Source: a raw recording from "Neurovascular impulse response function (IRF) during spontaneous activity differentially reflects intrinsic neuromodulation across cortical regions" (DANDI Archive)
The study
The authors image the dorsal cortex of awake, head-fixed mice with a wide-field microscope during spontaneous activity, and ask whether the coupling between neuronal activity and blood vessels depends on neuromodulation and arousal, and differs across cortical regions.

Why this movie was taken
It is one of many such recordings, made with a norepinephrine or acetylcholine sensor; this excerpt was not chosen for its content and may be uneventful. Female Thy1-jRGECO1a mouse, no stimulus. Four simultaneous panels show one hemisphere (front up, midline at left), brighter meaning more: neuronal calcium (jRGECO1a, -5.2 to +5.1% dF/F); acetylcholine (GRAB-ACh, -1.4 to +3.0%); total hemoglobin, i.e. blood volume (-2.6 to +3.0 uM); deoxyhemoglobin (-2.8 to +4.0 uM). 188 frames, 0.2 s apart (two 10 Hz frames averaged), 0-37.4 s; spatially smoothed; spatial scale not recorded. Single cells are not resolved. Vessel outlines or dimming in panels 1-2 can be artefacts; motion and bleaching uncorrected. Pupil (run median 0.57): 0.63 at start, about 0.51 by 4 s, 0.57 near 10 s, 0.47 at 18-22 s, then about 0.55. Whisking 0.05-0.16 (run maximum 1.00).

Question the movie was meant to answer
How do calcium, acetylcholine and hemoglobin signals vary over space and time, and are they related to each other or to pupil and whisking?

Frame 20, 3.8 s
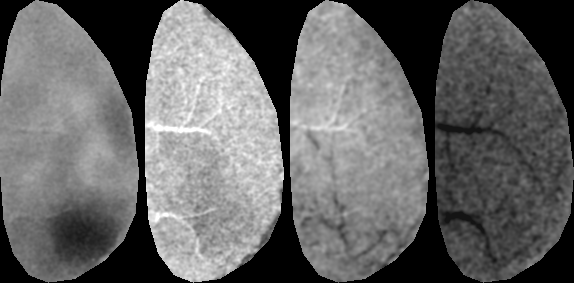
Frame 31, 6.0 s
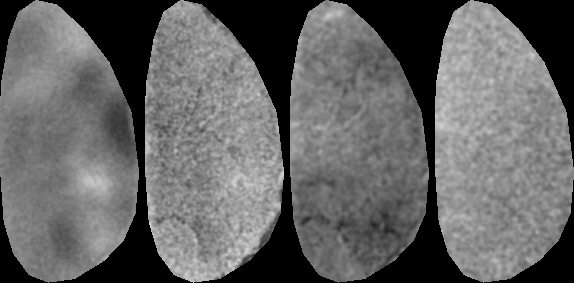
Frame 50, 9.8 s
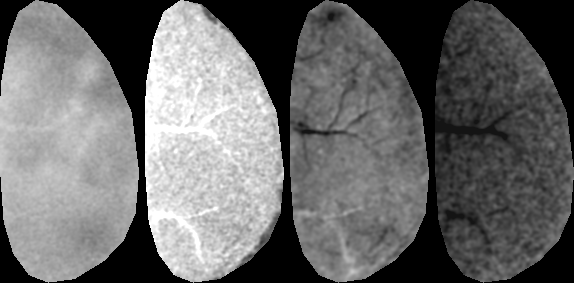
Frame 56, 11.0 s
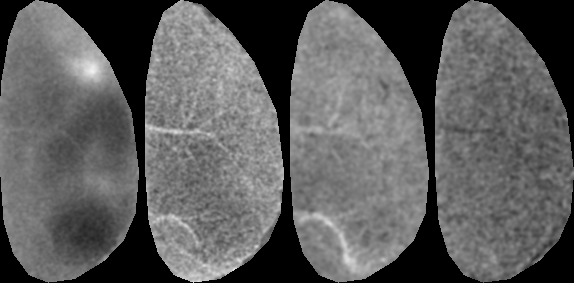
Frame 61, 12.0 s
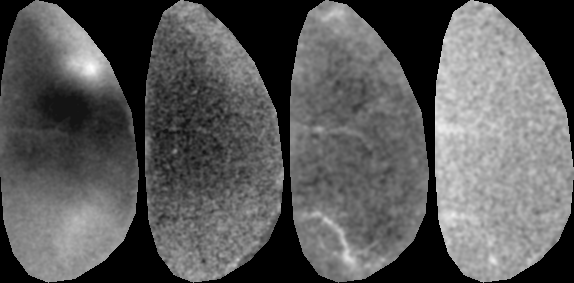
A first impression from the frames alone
Probable barrel cortex is often last to activate and last to fall silent. Seen: a crescent or ring of activity surrounds a quiet patch at 3.8, 5.2, 16.6 and 29.6 s. The patch itself is then active at 6.0, 17.0 and 30.4-30.8 s. It also persists as an island amid silence at 20.2, 30.8 and 36.2 s. Delay from ring to centre is about 0.4-0.8 s. Inference: spontaneous activity may enter this area from its surround, perhaps by horizontal spread or because local inhibition delays its up-state. The notes describe individual episodes but not this shared last-in, last-out order.

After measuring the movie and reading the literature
Whisker-area calcium lag, mostly in one clip
In 1 of 6 short clips a patch of side cortex, probably the whisker area, rises and falls on average about a tenth of a second after the rest of the hemisphere, much less than the 0.4-0.8 s read by eye, and part of even that delay may come from blood signals leaking into the calcium image.

Waves of calcium activity cross the resting mouse cortex. The first reader saw activity close around a quiet patch of side cortex, probably the whisker (barrel) area, which lit up 0.4-0.8 s later and then stayed lit as an island. Is that patch really last in and last out?

Mostly the tests say no. A late patch at normal bandwidth is present in 1 of 6 clips; the five others, one from the same mouse, have lags indistinguishable from zero. Within the clip, quiet-then-bright is no commoner than bright-then-quiet (10 v 9 of 16). In the opening example the hole and the island are different places. Whisker mapping, the decisive test, could not be run.

What is seen is smaller. At 16.6, 29.6 and 31.6 s a dim patch is ringed by brighter cortex, and at 20.2, 30.8 and 36.0 s much the same place is bright amid dimmer cortex. Over the clip it trails the rest of the hemisphere by 0.09 s (CI 0.05-0.14) and its ring by 0.04 s. About half of single rises and falls are clearly late (10 of 19, 10 of 17), and one of each clearly early. Few random patches do as much. Imposed delays were recovered, so a regular 0.4-0.8 s delay would have shown.

Blood signals may explain part or all of it. Regressing hemoglobin halves the broad lag, leaving it above zero, but cuts the slow lag from 0.21 to 0.02 s, no longer distinguishable from zero. That regression also removes true coupling between neurons and vessels, so it does not settle the matter.

Absence elsewhere is not complete. In the slowest band, chosen afterwards and with few cycles, both clips of another mouse show a raw lag of about 0.3 s, while the same mouse's second clip is early. Arousal does not explain this: in the main clip the lag was, if anything, smaller when the pupil was smaller.

My leading explanation, an inference, is that waves in this stretch happened to start in visual, trunk and some other cortex and reach a rather independent lateral patch a little later. Horizontal spread and inhibition are untested. Taking a 37 s excerpt could by itself give such an order; frame averaging should not.

The dataset record says nothing on activation order, and the source paper could not be reached. The nearest work opened maps calcium lags of similar size, ordered front to back under anesthesia and not awake (PMC5648115). Left as new is a 0.09 s late patch in one awake clip, of low interest until full, blood-corrected recordings show it.

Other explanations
1. Blood-signal contamination of calcium, about 25%. For: in main, regression removes about half of the broadband lag and nearly all of the 0.15-0.5 Hz lag; it takes 30% of the patch's slow variance but 1% of the rest's. Against: single-signal broadband regressions leave CIs above zero; HbT itself does not lag there (-0.015 s); such regression also removes real neurovascular covariance. Neither shown nor excluded.
2. A real slow or state-dependent barrel lag, about 12%. For: raw 0.15-0.5 Hz lag positive with CI above zero in 3 of 6 clips (2 of 4 mice), and the main clip has the smaller pupil of the same-mouse pair. Against: clearly early in 1 of 6; within main the low-pupil half lags LESS (0.061 v 0.125 s, p 0.15); in m211_95 likewise (-0.079 v 0.033, p 0.04); m211_91 same sign (p 0.43); only m152_72 has the predicted sign clearly (0.032 v -0.038, p 0.07); m260 no difference (p 0.94).
3. Fixed last-in, last-out barrel property by horizontal spread or inhibition, about 3%. Against: 1 of 6 clips, same-mouse offset early (median -0.087 s), changing hole position. The mechanisms themselves are untested by population calcium.
4. Chance and selection, about 5% for the whole lag. Picking striking frames is the likely source of the 0.4-0.8 s figure (10 v 9 order test), but does not explain the average lag's percentile and CI.

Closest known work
Nearest: PMC5648115 (opened): Thy1-GCaMP6 mice, pixelwise lag against whole-brain calcium. Same: method, and shifts of about 0.06-0.08 s. Differs: anterior-to-posterior order under anesthesia, reported absent awake; no barrel lag in the passages read. Left as new: only that one awake clip has a lateral somatosensory patch late by about 0.09 s.
PMC10015011 (opened): voltage imaging from anesthesia to wake; more sources, sinks and saddles awake; no barrel last-in order in passages read.
PMC8055070 (opened): anesthetized voltage imaging; sources predominate in primary somatosensory cortex, opposite to the claim, though one mode can be a somatosensory sink.
PMC5401891 (opened): S-to-V, S-to-RS and V-to-M motifs; V-to-M grows towards waking.
PMC9722264 (opened): anesthesia/sedation, mostly anterior-to-posterior slow waves.
PMC7189682 (opened): wave-origin pipeline under ketamine; no barrel result in passages read.

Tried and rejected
Arousal as the cause: dropped as leading reading, since within-clip pupil splits went the wrong way in 3 of 5 clips with pupil data. Peak correlation with the ring is insensitive because signals are shared (half-mixed 0.6 s reads 0.21 s), so rest-of-hemisphere and event crossings were added. m260 alone had ordered holes and islands (5 v 1 of 8 holes, percentile 100) but no lag. Moving the seed 10-12 px kept the main lag at 0.05-0.11 s. A single 15 s window in m211_95 gave 0.99 s, an unstable fit. m211_91 bootstrap after regression was uninformative.
Processing: the authors' dF/F projection merges layers and light scatter, which shares signal and shrinks lags; averaging two 10 Hz frames limits timing to interpolated 0.2 s steps but acts alike on all pixels, so it should not make a regional lag; clipping did not; excerpting 37 s of a 10-minute run with varying pupil could readily give a one-clip wave order; incomplete hemodynamic correction could produce part or all of the slow lag. Whether the authors' calcium was hemodynamically corrected was not established.

